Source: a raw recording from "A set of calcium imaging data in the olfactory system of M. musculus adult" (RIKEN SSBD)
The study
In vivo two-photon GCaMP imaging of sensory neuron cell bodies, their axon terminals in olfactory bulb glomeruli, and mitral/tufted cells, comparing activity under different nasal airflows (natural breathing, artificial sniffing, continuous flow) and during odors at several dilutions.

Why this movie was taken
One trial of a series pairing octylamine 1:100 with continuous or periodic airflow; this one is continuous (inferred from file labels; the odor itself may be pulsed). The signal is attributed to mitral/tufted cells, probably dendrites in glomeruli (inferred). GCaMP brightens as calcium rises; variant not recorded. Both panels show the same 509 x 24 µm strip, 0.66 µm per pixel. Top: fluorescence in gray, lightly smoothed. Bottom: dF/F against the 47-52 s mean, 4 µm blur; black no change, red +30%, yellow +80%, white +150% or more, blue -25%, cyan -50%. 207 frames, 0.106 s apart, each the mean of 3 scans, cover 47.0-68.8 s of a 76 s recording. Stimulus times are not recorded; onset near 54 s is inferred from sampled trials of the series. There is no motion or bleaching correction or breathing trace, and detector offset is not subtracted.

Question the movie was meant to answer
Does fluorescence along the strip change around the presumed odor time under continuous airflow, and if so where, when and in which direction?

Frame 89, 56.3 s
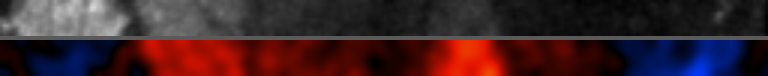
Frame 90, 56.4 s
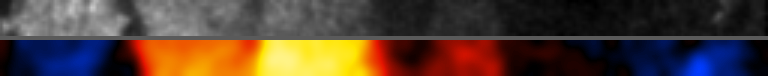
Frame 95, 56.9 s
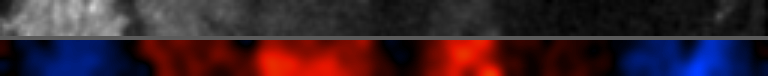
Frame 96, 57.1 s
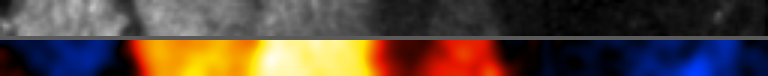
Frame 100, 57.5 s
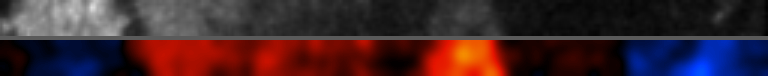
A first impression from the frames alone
Cell-sized foci in the patch keep raised calcium through the troughs. Seen: from 56.9-57.1 s on, two roughly 12-16 µm spots stay the most raised part of the patch in trough after trough (57.5, 58.1, 58.7, 59.4, 59.9, 60.5 s); the lower one is already visible at 56.3 s. At 60.7 s they stand out while tissue around them nears baseline, and at 61.3 s they look less suppressed than their surroundings. Known: juxtaglomerular somata, including external tufted cells, are about this size. Inference: one or two labelled cell bodies or thick dendrites clear calcium slowly or keep firing between bursts, so the patch's late clearance may partly belong to a few cells rather than the whole tuft. The notes treat the patch as uniform.

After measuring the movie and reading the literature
Two cell-sized spots hold calcium between odor bursts
In one smell-processing patch of one mouse's brain, two cell-sized spots kept their calcium raised between odor bursts and cleared it about twice as slowly as the tissue around them, at the same positions in all four recordings.

What cannot be tested comes first: no z-stack, marker or spike record exists here, so neither the cell type nor the cause of the slow signal is known. What is seen is two spots in one patch, in 4 of 4 trials of the same strip.

The patch, probably one glomerulus of mitral/tufted dendrites, brightens in about ten bursts 0.6 s apart during odor, in both airflow modes. In the gray panel, without the 4 µm blur, the two spots are visible between bursts. In the main movie they keep 30-34% of their peak rise in late troughs; control discs keep 15% (maximum 20%). Over four movies the spots exceed every control disc in 45 of 48 late troughs, and a blind search returns the same two places as the strongest late signals each time. After the last burst they decay with 0.37-0.53 s against 0.20-0.23 s for the surround. Of 73 slow pixels in the patch over the four movies, 72 lie within 8 µm of a spot. Averaging three scans, light smoothing and the narrow strip widen the spots and cut one of them, but cannot create a local slow signal at fixed places; drift and saturation are excluded.

Details change: true width is about 7-10 µm, the distance about 23 µm, and the excess starts 0.7-1.5 s after response onset. Against a clean picture: three troughs fail, the half-decay time of one spot in trial 5 is not prolonged, and a weaker third maximum lies at the upper edge.

A surround copy plus a slowly integrated copy fits each spot (R2 0.993 and 0.997 against 0.91). The best reading is one or two labelled cell bodies, or thick dendrites, adding slow calcium to fast neuropil. Yet the fitted 1.8-2.0 s and the measured 0.9-1.45 s fade differ, so one passive time constant is not the full account, and continued firing stays possible. The reader's wider inference, that these cells make the patch clear late, is not supported: the surround without them has its own 0.20-0.23 s decay, and few pixels are slow.

The record does not mention this; the source paper was not found. The nearest paper opened, PMC6597857, already shows tufted somata differing in timing from the neuropil of their own glomerulus. Left as new is the build-up and slow clearance over sniff-rate bursts, at two spots in one site. The practical point is small: a whole-glomerulus average can mix two time courses.

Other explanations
1. Same kinetics with higher amplitude or lower baseline (display effect). Offset-independent trough/peak ratios and decay differ; equally bright spots elsewhere in the patch have low troughs. Under 0.02.
2. Noise, blur or choice of region. Present without the 4 µm blur and found blind in 4 of 4 movies. Under 0.01.
3. Motion, bleaching or saturation. Drift at most 0.2 px, gray maximum 139 of 255, return to the surround's course after odor. About 0.01.
4. Thick dendrite cut across, no soma. FWHM and unknown axial blur allow it. About 0.25.
5. Continued firing between bursts (a sister cell with a different response). The residue outlasts a typical GCaMP6f decay (about 150 ms in cortex, cited in PMC7378796) and one passive time constant does not fit fully; but the indicator is unknown and slow clearance nearly suffices. About 0.35; compatible with somata.
6. Labelled periglomerular or short-axon interneuron, or a non-neuronal cell. Glomerular interneurons decay more slowly and variably than tufted cells (PMC4219419), which speaks for it; the inferred mitral/tufted labelling speaks against. About 0.15.
7. Missing late undershoot at the foci. Seen as part of the picture (-0.004 vs about -0.025), but does not explain high troughs during odor. As sole cause 0.05.

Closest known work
PMC6597857 (passages opened) is nearest: mouse bulb, GCaMP6f, artificial inhalation. Superficial tufted somata differ from each other and from the neuropil of their own glomerulus in time to peak and duration; periglomerular somata hard to see at rest are clear in response maps. Same: cell-sized signals differing in time from the same glomerulus. Different: single inhalations at 0.25 Hz, no build-up over bursts and no trough retention in the passages read. What is left as new is only that detail: slow build-up and slow clearance at two spots over bursts 0.6 s apart.
PMC4219419 (passages opened): tufted cells decay fast and homogeneously, glomerular interneurons slower. Different: no comparison with neuropil of the same glomerulus in the passages read.
PMC3578271 (passages opened): juxtaglomerular ON, OFF and inhibited responses close to the glomerulus; no decay comparison with neuropil seen.
PMC3610170 (passages opened): sniff-locked mitral/tufted glomerular signals; no foci seen.
PMC7378796 (passages opened): sniff-locking of mitral and tufted somata; no kinetics within a glomerulus seen.
PMC5890244 (abstract only): sister mitral/tufted cells of one glomerulus respond with temporal diversity.

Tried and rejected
Higher amplitude alone, chance (68 overlapping non-focus discs per movie) and selection of regions (blind search) were tested and rejected. Saturation rejected. Slow clearance versus continued firing: undecidable, because the rise constant of the residue runs from 0.7 to over 3 s depending on the scale factor. Foci in the other three bright regions: none slower than 0.34 s in the two continuous trials; in the periodic trials the fit for x 85-122 sat at its 0.05 s lower limit because activity resumes after odor, so that control is not valid there. Isolated late spots at x about 38-41 at the edge of the leftmost bright region appear in trials 6, 7 and 8 at differing places; not pursued, so the strip may hold further slow spots.

